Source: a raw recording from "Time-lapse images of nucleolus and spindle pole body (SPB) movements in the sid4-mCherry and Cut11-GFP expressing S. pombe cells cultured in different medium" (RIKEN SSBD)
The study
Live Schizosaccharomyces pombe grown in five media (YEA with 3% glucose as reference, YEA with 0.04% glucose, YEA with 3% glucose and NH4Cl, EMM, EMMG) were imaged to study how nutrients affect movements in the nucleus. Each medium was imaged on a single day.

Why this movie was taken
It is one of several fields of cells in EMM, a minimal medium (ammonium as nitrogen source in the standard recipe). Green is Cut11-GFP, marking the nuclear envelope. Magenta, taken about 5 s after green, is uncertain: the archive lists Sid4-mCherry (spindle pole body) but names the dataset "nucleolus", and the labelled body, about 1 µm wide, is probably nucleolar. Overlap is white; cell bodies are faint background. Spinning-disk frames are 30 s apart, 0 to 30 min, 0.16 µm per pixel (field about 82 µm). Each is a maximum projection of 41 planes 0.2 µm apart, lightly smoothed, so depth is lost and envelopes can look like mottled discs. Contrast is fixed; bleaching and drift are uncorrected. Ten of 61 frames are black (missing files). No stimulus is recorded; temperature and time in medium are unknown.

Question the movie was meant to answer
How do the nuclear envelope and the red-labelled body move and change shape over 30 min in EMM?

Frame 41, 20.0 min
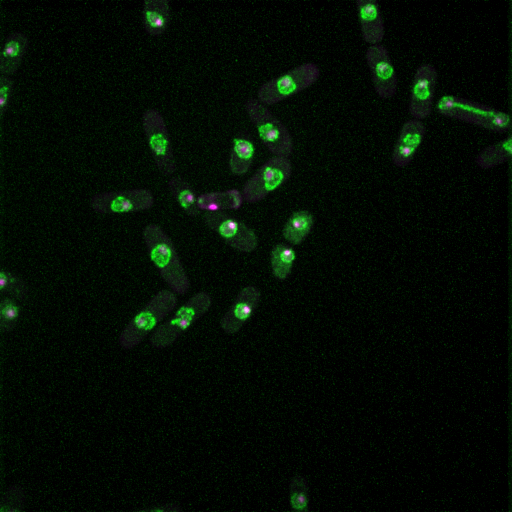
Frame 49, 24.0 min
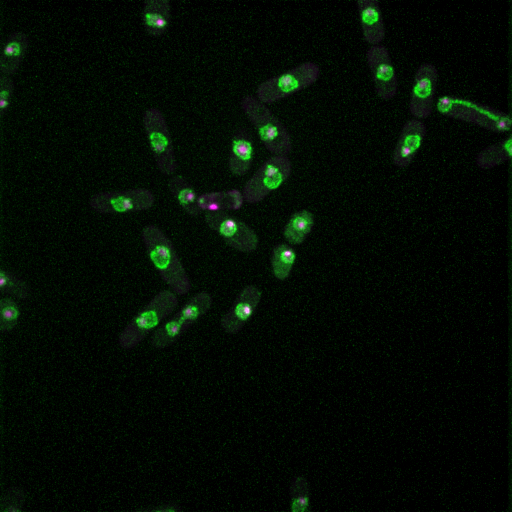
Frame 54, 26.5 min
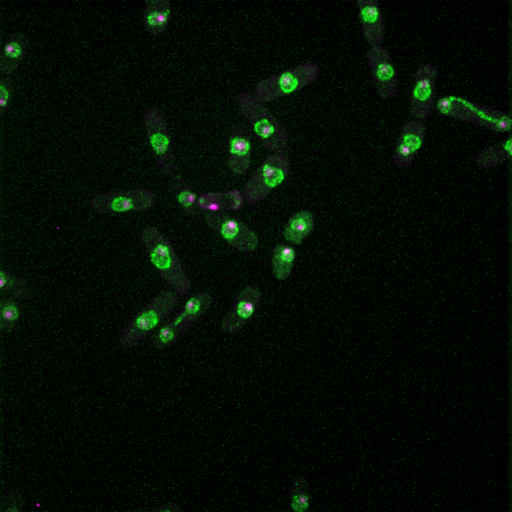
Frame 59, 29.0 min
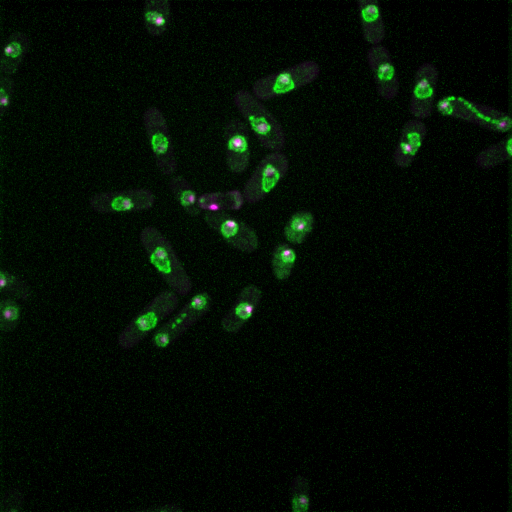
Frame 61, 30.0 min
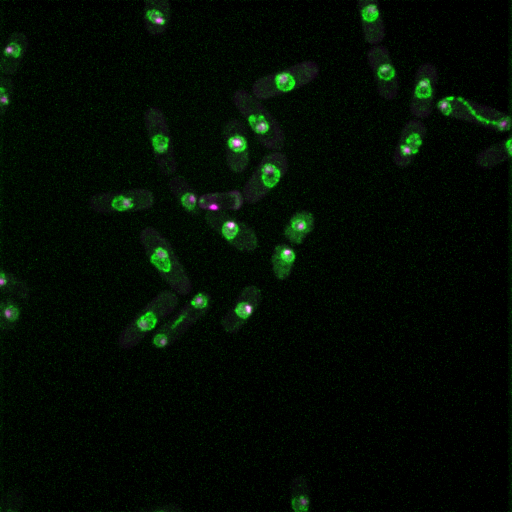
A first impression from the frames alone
The Cut11 bridge keeps lengthening by bending for minutes after the daughter nuclei stop separating. Seen: separation stalls just under 10 µm by about 24 min, while the bridge goes from nearly straight at 18-20 min to bowed, then S-shaped, and its contour reaches about 11 µm by 30 min. It still spans both daughters about 17 min after two lobes resolved. Known: anaphase B spindles elongate inside a continuous envelope and normally disassemble once they reach full length. Inference: the spindle may keep elongating against nuclei blocked at the cell ends, so the stop signal would not be set by nuclear separation. Alternatively the spindle is gone and membrane is still being added or fed into a slack bridge. The two readings imply different controls on when the spindle and bridge are dismantled.

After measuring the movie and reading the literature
Nuclear bridge bends after daughter nuclei stop separating
In one fission yeast cell in minimal medium, the thin membrane bridge between the daughter nuclei bowed into an S and looked longer over about six minutes after the nuclei stopped moving apart; the images are flattened and the spindle is not labelled, so neither true lengthening nor its cause is established.

Two tests the claim needs, tracing in 3D and a tubulin or pole label, cannot be run on these projected files, so the cause is untested and true lengthening is not secured.

Fission yeast divides its nucleus within a persistent envelope; the stretch between the daughters becomes a thin tube around the spindle and later opens locally, after which the spindle is dismantled (PMC9018073).

Seen in one cell: the red bodies reach 9.77 um apart by 24 min and stay at 9.7-9.9 um to 30 min, while the projected Cut11 path between them grows from 10.0 to 11.1 um and bows from 0.9 to 1.6-1.7 um, turning into an S. It still spans both nuclei at least 16.5 min after lobing. But bowing began before the stall, only 0.34 um of the gain lies in the middle 70% of the span, and the left red body shifts sideways.

Counted elsewhere: of five bridges traced to a plateau, three bowed clearly (this one, one in EMMG, one in YEA), one YEA cell marginally, and one YEA cell stayed straight, which shows the tracer does not create bends. Contour growth after the stall occurred in one of five. In the other four, Cut11 gaps appeared within about 2-4 min of the plateau, so this cell's six minutes without a clear gap is the unusual part. The second cell in the field was still separating and does not test it.

The leading explanation, about 45%, is a spindle pushing against nuclei held near the cell ends. A YEA bridge that straightened before gaps appeared and whose nuclei then fell back fits, but its bow had been fluctuating and the straight YEA cell fell back too. Projection plus movement at the left end is nearly as plausible for the lengthening: in a turning YEA cell, bow reads 1.28, 0.44 and 1.41 um in successive frames. A slack, membrane-fed bridge remains possible; bridge Cut11 signal rises about 15% with the contour.

The record reports none of this. The nearest paper opened, PMC7619396, reports anaphase spindle buckling in a lipid mutant, with wild-type spindles 'largely straight' in rich medium. The idea that nothing intrinsic stops sliding is stated in PMC9018073 from budding yeast mutants. What is left is a single-cell bow at constant separation: a modest new case of a known kind. The test is Cut11 with tubulin in 3D, asking whether microtubules fill the bend.

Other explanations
1. Projection (a bow rolling into the image plane) plus sideways shift or rotation of the left nucleus: about 30% as main cause of the apparent lengthening. For: in YEA E, which turns, bow reads 1.28, 0.44, 1.41 um in successive frames; in this cell most growth is near the ends. A bow already in 3D at 24 min could give the later 2D gain at constant length. Against: smooth growth over 6 min; unchanged outline, which rolling about the long axis would not alter anyway.
2. Spindle gone, membrane fed into or left slack in the bridge: about 20%. For: background-subtracted bridge Cut11 signal rises about 15% (96 to 111 units) from 24 to 30 min, similar to the contour, though the sampled mask lengthens with the path. Against: nuclei do not fall back as in YEA C and D; weak, because EMMG did not fall back by 10 min either.
3. Abnormal membrane supply or sick cell: about 5%; envelope lobes form and separate normally.

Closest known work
Nearest, PMC7619396 (opened at passages): with tubulin imaging, wild-type S. pombe anaphase spindles in rich medium stay 'largely straight'; 31% of dgk1-deleted cells buckle, giving bow-shaped nuclei, attributed to limited envelope expansion. Same: bowing in anaphase attributed to compression. Differs: mutant membrane supply there; here the bow is in a fully drawn-out bridge. Left as new: a bow growing for 6 min at constant separation in 1 cell.
PMC9018073 (opened at passages): the bridge encloses the spindle and opens locally, leading to spindle disassembly; anaphase spindles can last up to 40 min if disassembly is delayed; cites budding yeast mutants whose spindles elongate until cut, 'suggesting that no mechanism exists to stop sliding'. Same: the stop-signal idea, already in print. Differs: no bent-bridge measurement in passages read.
PMC6391065 (opened at passages): spindle length scales with cell size, total spindle duration about 30 min; no bending in passages read.
PMC8205488 (opened at passages): Klp9 and elongation; no buckling in passages read.
PMC1993828 (opened at passages): envelope tether mechanics; no late-bridge bending in passages read.
PMC4728079 (not opened; search hits): lipin and envelope expansion, apparently the Makarova 2016 paper cited by PMC7619396 for buckling.

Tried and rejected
Seeds failed for YEA D, E and some C frames and for YEA C; redone in a check, failed values unused. EMMG frame 9 in a check had one end misplaced (separation 7.94, against 7.47 um) and is unused. Nuclear-centre and neck-to-neck values jump 1-4 um and were rejected. YEA D is a control for the tracer: contour/chord 1.00-1.01 throughout its plateau. Smoothing changes did not alter the main-cell trend. No comparison of media: one or a few cells, one day each. A Cut11 gap may be loss of pores rather than a membrane break, so bridge 'breaking' times are marker times only. Literature searches matched titles and abstracts; primary papers on bridge disassembly (Dey 2020, Lucena 2015) were not reached.

